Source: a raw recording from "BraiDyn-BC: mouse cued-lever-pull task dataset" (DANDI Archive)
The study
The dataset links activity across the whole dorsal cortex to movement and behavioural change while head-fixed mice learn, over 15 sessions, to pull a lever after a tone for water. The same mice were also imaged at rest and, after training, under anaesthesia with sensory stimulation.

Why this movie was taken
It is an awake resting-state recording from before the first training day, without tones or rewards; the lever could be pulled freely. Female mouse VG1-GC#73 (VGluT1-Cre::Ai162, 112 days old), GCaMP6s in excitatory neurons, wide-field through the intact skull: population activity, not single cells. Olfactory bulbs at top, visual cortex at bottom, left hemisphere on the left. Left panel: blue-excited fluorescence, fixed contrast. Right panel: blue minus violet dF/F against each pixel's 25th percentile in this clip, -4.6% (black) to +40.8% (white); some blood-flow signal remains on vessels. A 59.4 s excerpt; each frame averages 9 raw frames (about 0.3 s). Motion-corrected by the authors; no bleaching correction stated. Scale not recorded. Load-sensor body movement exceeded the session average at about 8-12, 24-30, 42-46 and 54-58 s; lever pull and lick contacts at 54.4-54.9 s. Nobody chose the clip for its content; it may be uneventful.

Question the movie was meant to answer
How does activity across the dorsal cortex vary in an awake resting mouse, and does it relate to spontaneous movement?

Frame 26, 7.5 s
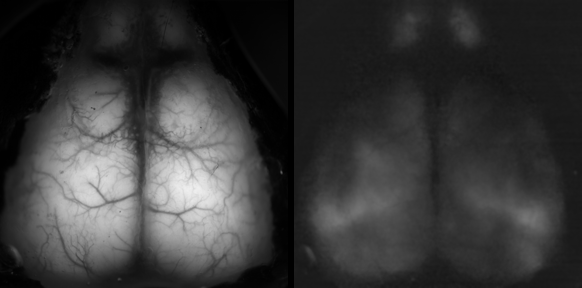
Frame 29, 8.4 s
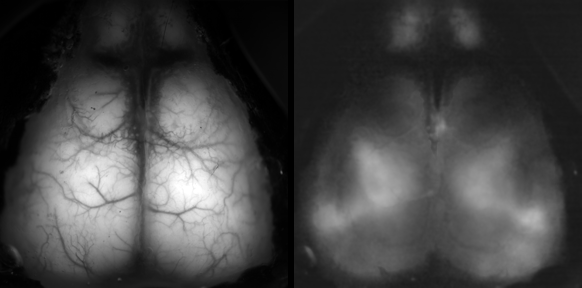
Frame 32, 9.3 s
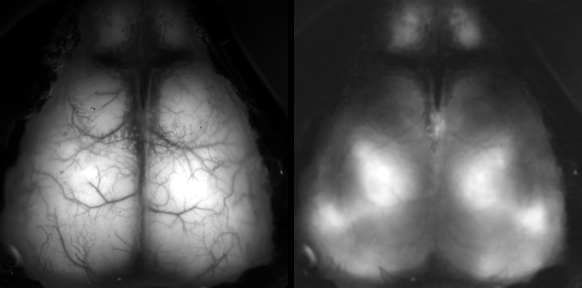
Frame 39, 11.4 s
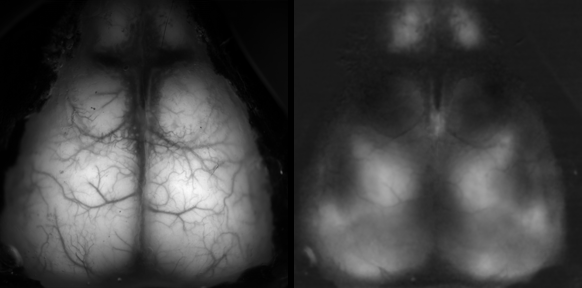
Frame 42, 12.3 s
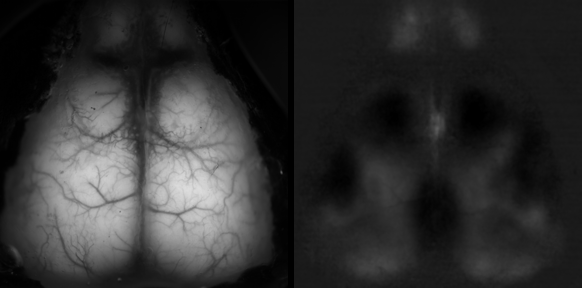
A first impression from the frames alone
Four different onset routes converge on one similar body-map pattern. Each bout ends in much the same paired trunk-limb activation, but each enters it differently. In bout 1 the bulbs and posterolateral band lead (7.5 s). In bout 2 trunk-limb cortex is already raised while visual cortex is low (23.7-24.0 s). In bout 3 retrosplenial, medial frontal and posterolateral areas rise over a broad posterior lift (42.0-42.3 s). In bout 4 frontal-lateral cortex leads with the bulbs below reference (53.1-54.9 s). A single fixed arousal-then-movement sequence would not predict this. Inference: different triggers (sniff/whisk, postural adjustment, arousal or internal state, goal-directed action) may feed a common postural feedback stage. With only four bouts and coarse sensor timing, small differences in prior movement could also explain it.

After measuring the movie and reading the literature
Three similar movement onsets and one different
In one resting mouse, three of four movement bouts switch on nearly the same cortical pattern and the fourth, with a lever pull and spout contact, switches on a different one, so there is no good evidence for four separate routes into movement.

The deciding tests, frame-rate load alignment and video labels over many bouts, cannot be run here, and four bouts give little power. Within that limit, the reader's frames are right but the reading of four routes is not supported.

In 4 of 4 bouts the described preludes are visible. Brain shift is under 0.1 pixel, so they are not image motion. Yet when the cortex ignites, 3 of 4 bouts show nearly one map (r 0.90-0.95 over 0.9 s). Bout 4, the only one with a lever pull and spout contact, shows another (0.09-0.31), and at its peak still matches less well (0.80-0.89 against 0.96-0.98). This survives subtraction of the preceding activity, though less sharply (0.83-0.92 among three, 0.26-0.50 with bout 4).

The preludes are of two sorts. Those of bouts 1 and 2 already resemble the coming pattern more than any quiet window does, in 16 of 16 analysis settings, and the load sensor was raised in the preceding bins (0.8 and 0.5). Small movements had probably begun, though preparatory activity is not excluded. Those of bouts 3 and 4 sit inside the range of resting fluctuation; prelude 4 recurs at 17-21 s with no bout, while prelude 3 has no close match. As a set, the four preludes are no more unlike each other than quiet moments in 15 of 16 settings; one gave P = 0.011.

In the same mouse three weeks later, 5 of 8 events match bouts 1-3, 2 match bout 4 and 1 matches neither. Two discrete classes would be too strong: after baseline subtraction several events become intermediate. Spout contact goes with the frontal-lateral pattern only loosely (20 events in 4 movies; P = 0.060 for the ratio, 0.013 for the rise, both chosen after looking), and three non-contact events score as high as contact ones. One other mouse agrees with one bout of each kind; a third does not separate.

Averaging nine frames and the slow indicator blur onset order and carry earlier activity into the rise, which inflated the apparent gap. They do not by themselves make bout 4 different, because the contact bouts of the two sessions still match after subtraction (0.81).

Seen: the maps and their similarities, mainly in one mouse. Untested: which body parts move, and any trigger such as sniffing, posture or arousal.

The source passages read do not report this. The nearest opened paper, PMC9671502, already shows that pre-movement widefield activity differs by self-initiated movement. What remains new is one mouse's example of similar resting onset maps three weeks apart.

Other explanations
1. Small movement already under way (whisk, sniff, posture), for the preludes of bouts 1 and 2. For: template match above all quiet windows; raised load bins; pre-map 1 recurs at 3.0-3.3 s (r 0.83-0.86, load 0.4) without a bout. Against: 2 s load bins cannot time it; preparatory neural activity would look the same. About 65%.

2. Ongoing resting activity, for the preludes of bouts 3 and 4. For: both inside the quiet range; pre-map 4 recurs at 17-21 s (up to 0.89) without a bout. Against: pre-map 3 has no close recurrence (maximum 0.53); the low-power dissimilarity test reached P = 0.011 in 1 of 16 settings. About 55%.

3. Four triggers feeding one postural stage (the reader's reading). For: preludes differ by eye. Against: 3 of 4 rises are near-identical and bout 4 does not fully converge; pre-map 4 recurs without a bout, and the four are not shown to recur as types before bouts. About 7%.

4. Processing. Averaging 9 frames (0.3 s) and slow GCaMP6s blur onset order and carry earlier activity into the rise; the per-clip 25th-percentile baseline and black clipping affect the lows; residual blood-flow cannot be excluded without the violet channel. The carry-over did inflate the class gap. As the whole explanation, about 5%.

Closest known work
Nearest: PMC9671502 (passages opened). Same: widefield calcium before self-initiated lever pulls and spontaneous limb movements, tested against random states, with pre-movement activity differing by movement (motor cortex inhibited from about 5 s before pulls, active from about 2 s before unrewarded left limb movements). Differs: trained pulls, hundreds of trials, decoding. Left as new here: only the example that resting bouts in one mouse have similar onset maps three weeks apart.

PMC12871110 (passages opened): resting motifs and the second before forepaw movements. Differs: genotype comparison.

PMC10120783 (passages opened): spontaneous versus motorised locomotion differ before and at start. Differs: locomotion, connectivity.

PMC11136495 (passages opened): twitch, whisk and walk align with different neuron groups. Differs: two-photon, preliminary.

PMC10645427 (passages opened): widefield with spikes. Differs: no onset classes in the passages read.

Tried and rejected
- Two discrete classes (my first reading): narrowed. After subtracting pre-onset maps, the pairwise correlations of 12 same-mouse events form a graded spread.
- All pre-maps are ordinary quiet activity (my first reading): wrong for bouts 1 and 2.
- Four-way split: rejected.
- Contact as a full label: not established (ratio P = 0.060; rise P = 0.013, post hoc). It rests on 7 contact events in 4 movies, 4 of them in one mouse.
- Lever pull alone as the label: rejected; pulls near 27.4, 38.1, 50.1 and 58.5 s give ratios 0.04-0.24.
- Other movies' mean pre-pre r: -0.04, -0.51 (one pair), -0.07, against quiet means 0.08, 0.07, -0.17.
- Ten quiet PCs capture 0.87-0.98 of each pre-map and a median 0.89 of held-out quiet windows. This is not specific: pre-map 1 is also captured although it is template-like.
- Own pre-map in peak residual: 0.59, 0.30, 0.13, 0.33, inconsistent.
- Movement timing from image edges: not usable.
- ROIs in other mice were set by eye.
- Not possible here: frame-rate load alignment, video labels, clustering of hundreds of bouts.

